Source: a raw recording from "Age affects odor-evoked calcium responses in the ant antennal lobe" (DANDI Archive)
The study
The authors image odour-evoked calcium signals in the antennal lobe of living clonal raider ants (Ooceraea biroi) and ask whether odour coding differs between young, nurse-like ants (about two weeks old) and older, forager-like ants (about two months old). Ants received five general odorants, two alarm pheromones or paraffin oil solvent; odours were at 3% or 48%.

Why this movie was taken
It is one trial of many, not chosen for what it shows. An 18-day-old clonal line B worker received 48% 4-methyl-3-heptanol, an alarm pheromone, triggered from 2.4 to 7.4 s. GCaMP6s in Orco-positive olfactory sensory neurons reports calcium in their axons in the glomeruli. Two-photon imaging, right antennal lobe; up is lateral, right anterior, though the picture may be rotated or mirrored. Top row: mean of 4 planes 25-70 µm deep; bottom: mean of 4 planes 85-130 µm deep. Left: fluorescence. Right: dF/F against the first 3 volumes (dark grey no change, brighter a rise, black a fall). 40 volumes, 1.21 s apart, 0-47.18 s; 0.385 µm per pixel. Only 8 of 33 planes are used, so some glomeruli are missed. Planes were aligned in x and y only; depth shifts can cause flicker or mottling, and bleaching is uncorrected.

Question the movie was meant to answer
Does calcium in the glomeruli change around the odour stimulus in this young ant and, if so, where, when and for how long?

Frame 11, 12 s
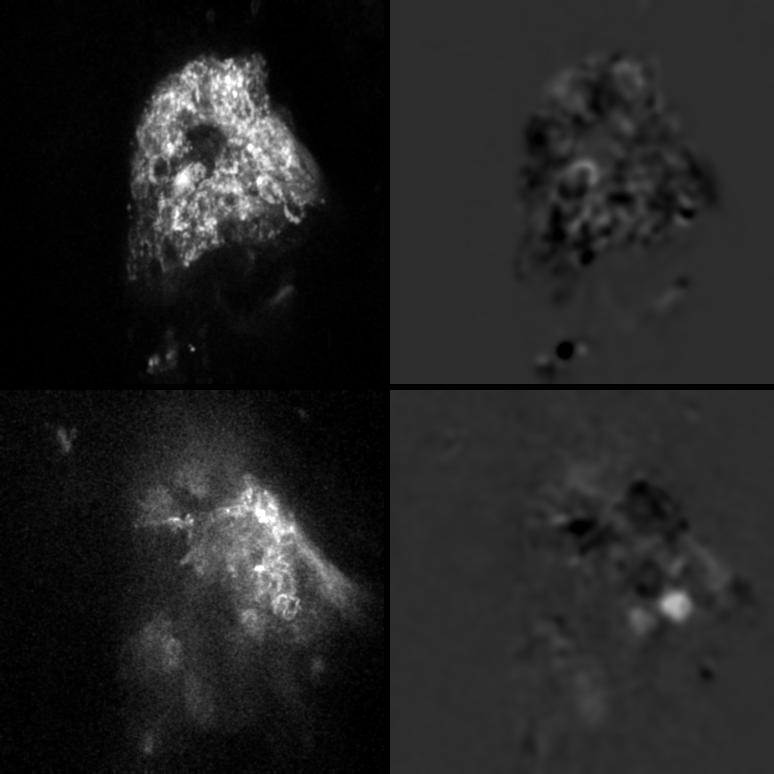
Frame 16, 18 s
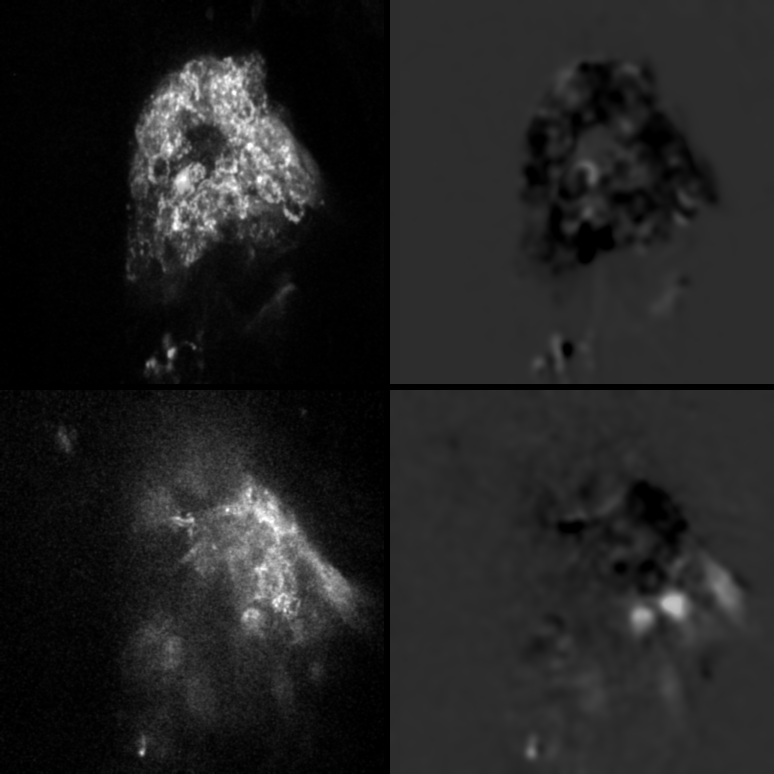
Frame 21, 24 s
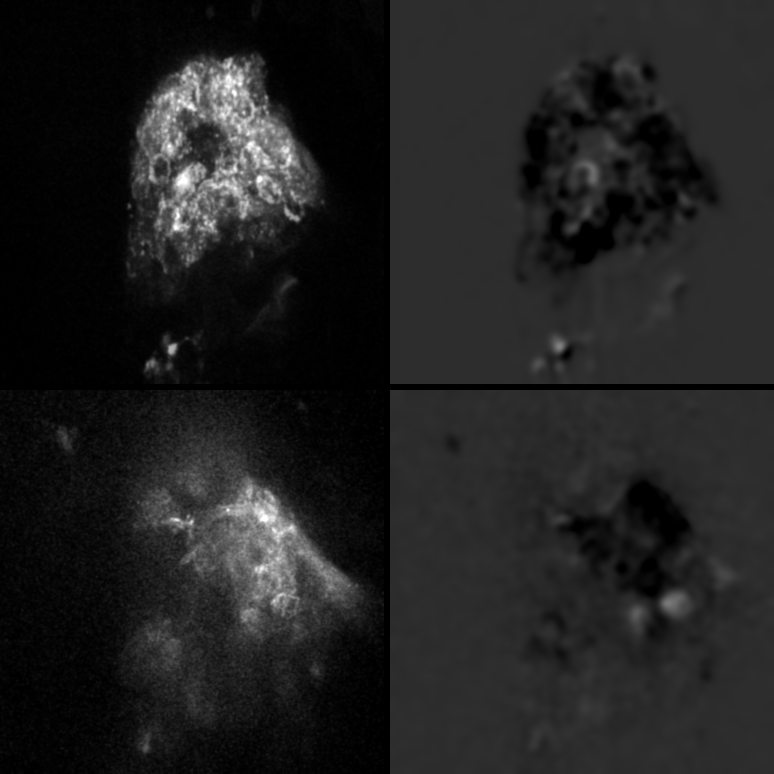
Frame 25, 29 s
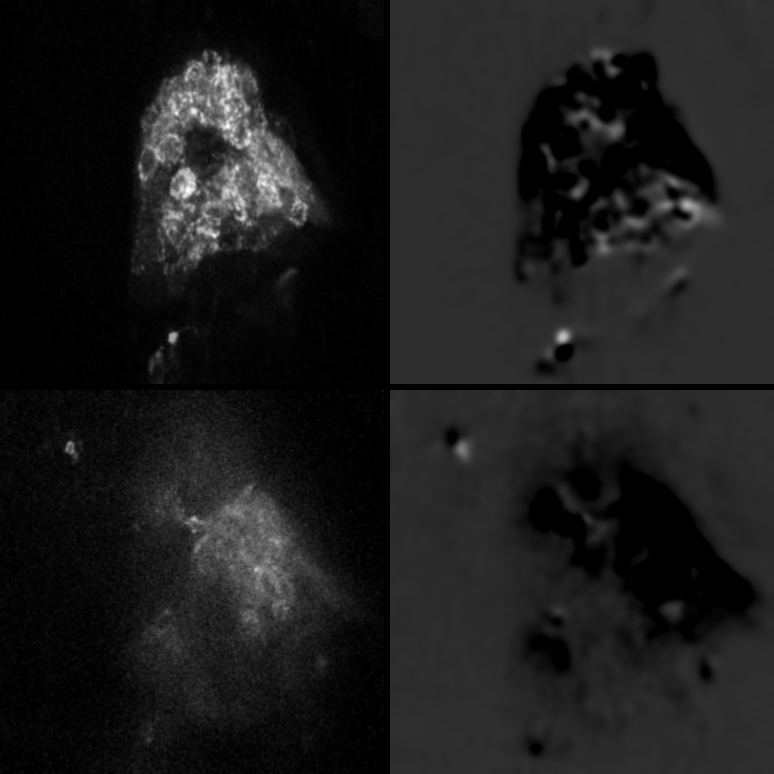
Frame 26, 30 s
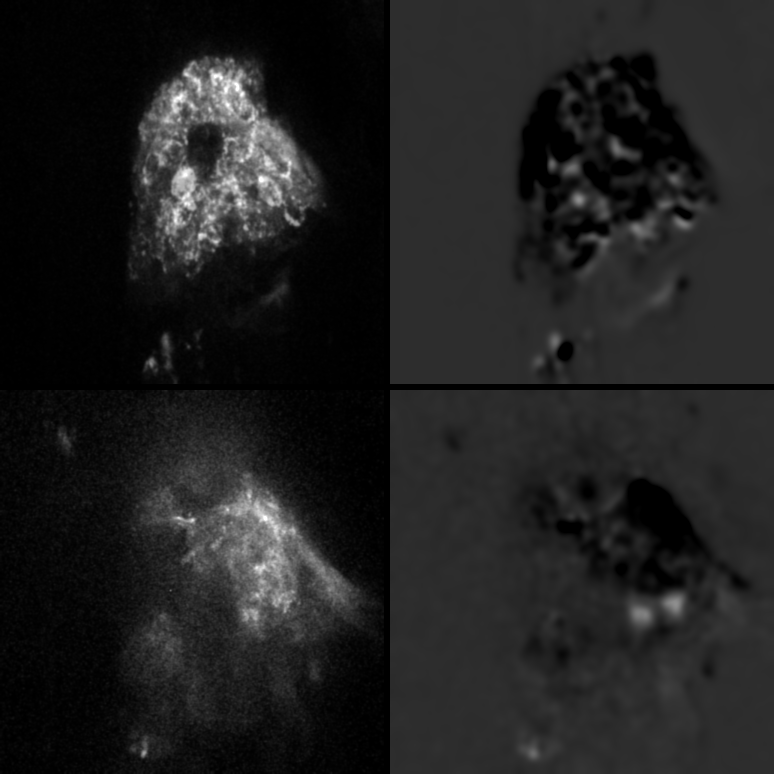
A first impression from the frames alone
Receptor terminals keep a high calcium plateau for over 10 s after the odour trigger ends, with a residue at 33 s. Seen: the glomerulus is compact by 10 s, stays about twice its resting brightness to about 22 s, and is still about a third above rest at 33 s, while nearby neuropil dims. Known: GCaMP6s alone usually clears within a few seconds. Inference: receptor neurons keep firing, or pheromone lingers on the sensilla. A long-lived input line for an alarm pheromone could keep the alarm state going beyond the cue, but delivery kinetics are the plainest alternative.

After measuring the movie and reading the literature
Odour signal in ant glomerulus fades slowly
After a 5-second trigger of alarm pheromone, one cluster of an ant's smell-nerve endings stayed bright for about 15 seconds and recovered by about 35 seconds; slow fading also appears in 4 of 5 other trials, including one with an ordinary odour, and its cause was not tested.

Several needed tests could not be run: no odour measurement at the antenna, no spikes, no solvent trial, no general odorant in the same ant. The one same-ant, same-odour repeat came out against a robust long tail, although it is badly damaged by motion. What holds the signal up is therefore untested.

What is seen is solid for one glomerulus and fair for its neighbour. At the medial edge of the deep neuropil, receptor axon terminals brighten from 6-7 s, reach about twice rest at 10.9 s, stay 1.6-2.2 times rest to 21.8 s, are 27-43% up at 30-33 s, and return near rest by 35 s. It is better called a slow decay, tau about 16 s, than a plateau.

Could the picture-making produce it? Each deep image averages four planes 15 µm apart, aligned only sideways, and the brain visibly shifts in depth. Yet after removing shared changes, the early response beats the 99th percentile of about 350 random regions under all four settings; the late residue does so clearly in three of four. Direct depth matching leaves only a small residue at 31-33 s, so that last part is less sure. Saturation is negligible.

In the other movies, 4 of 5 have at least one region holding half its peak 10-13 s after the trigger: both ketone regions in the same ant, 20 of 20 overlapping regions in ant 2, 2 of 4 in ant 3, and, in an old ant given isopropanol, 1 of 2 inside the lobe. So a tail of that length is not confined to alarm pheromone in these six movies. Against a wholly general account, the residue at 29-33 s is a larger share of peak here (0.40, 0.30) than with isopropanol (0.04, 0.13), with ant, age and odour confounded.

My inference is late arrival and slow clearance of concentrated odour, plus slow axonal calcium. The glomerulus reaches half-height only after the trigger ends, and the authors put their peak at volumes 9-14. But regions in ant 3 differ widely in decay within one trial, so receptor properties must contribute too.

The closest paper opened finds that sustained moth pheromone responses came largely from odour sticking to tubing, with some sustained firing left over; prolonged receptor axon responses are also known in flies. The source paper's captions describe such time series and its measure integrates to volume 40, but I could not see the figures. The idea that this line sustains alarm has no behavioural evidence here. Little is new.

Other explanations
1. Receptor neurons keep firing after odour is gone: about 17% as main cause. For: differing decays within one trial (ant 3) and precedent in moth and fly. Against: no spikes or odour measurement; same-ant repeat does not show it clearly.
2. Depth shift or plane averaging: under 5% for the main response, which beats the 99th percentile of about 350 random regions in all 4 settings; about 12% that it makes most of the 30-33 s residue (a check for, a check against the residue).
3. A long input line specific to alarm pheromone: about 3%. One in-lobe isopropanol region has a comparable tail to 21 s, but its residue at 33 s is smaller; never tested in the same ant or with behaviour.
4. Slow buffering or indicator alone, firing ended: about 5-8%; tau about 16 s is long for GCaMP6s (established knowledge).
5. Saturation: excluded in A (0.2% of pixels).

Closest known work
Nearest opened: PMC11449909 (passages). Moth and Drosophila receptor neurons; earlier sustained moth pheromone responses attributed to odour sticking to delivery tubing, yet some sustained activity remained and could last over 15 min. Same: response outlasting pheromone. Differs: spikes, other species, controlled delivery.
PMC11265976 (opened, not every section): same dataset; plots time series, does not discuss pheromone tails in text read.
PMC5960692 (passages): Drosophila receptor axons, GCaMP, 'prolonged' responses as a class under near-rectangular PID-checked pulses; most positive responses fell quickly and reached baseline within a 20 s recording.
PMC4994068 (passages): strong odour prolongs fly receptor firing and presynaptic calcium, on a scale of seconds in the passages read.
PMC10334690 (id from memory): could not be opened, so earlier clonal raider ant time courses are unchecked.
Left as new: only a measured decay for one or two glomeruli in one ant, probably already within the paper's plotted averages.

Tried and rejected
My earlier count of '5 of 5 other movies' is withdrawn: a uniform criterion gives 4 of 5, and the same-ant repeat fails. My earlier two-component in-sample sd of 0.06 was optimistic; leave-one-out gives 0.08-0.19. Neuropil ratio leaves a false late plateau near +0.5 because refocusing dims neuropil more than A, and log-linear detrending inflates it likewise: neither is used for the main movie's tail. 24 of 52 candidate regions were... see counts: accepted were 4 of 7 main, 1 of 11 repeat, 2 of 3 ketone, 20 of 22 ant 2, 4 of 4 ant 3, 3 of 5 isopropanol, i.e. 34 of 52; 18 were rejected for noise, jitter or size. One accepted main region (365,141) is a flickering spot outside the neuropil and is not counted as a glomerulus. Random null regions overlap, so they are not independent.

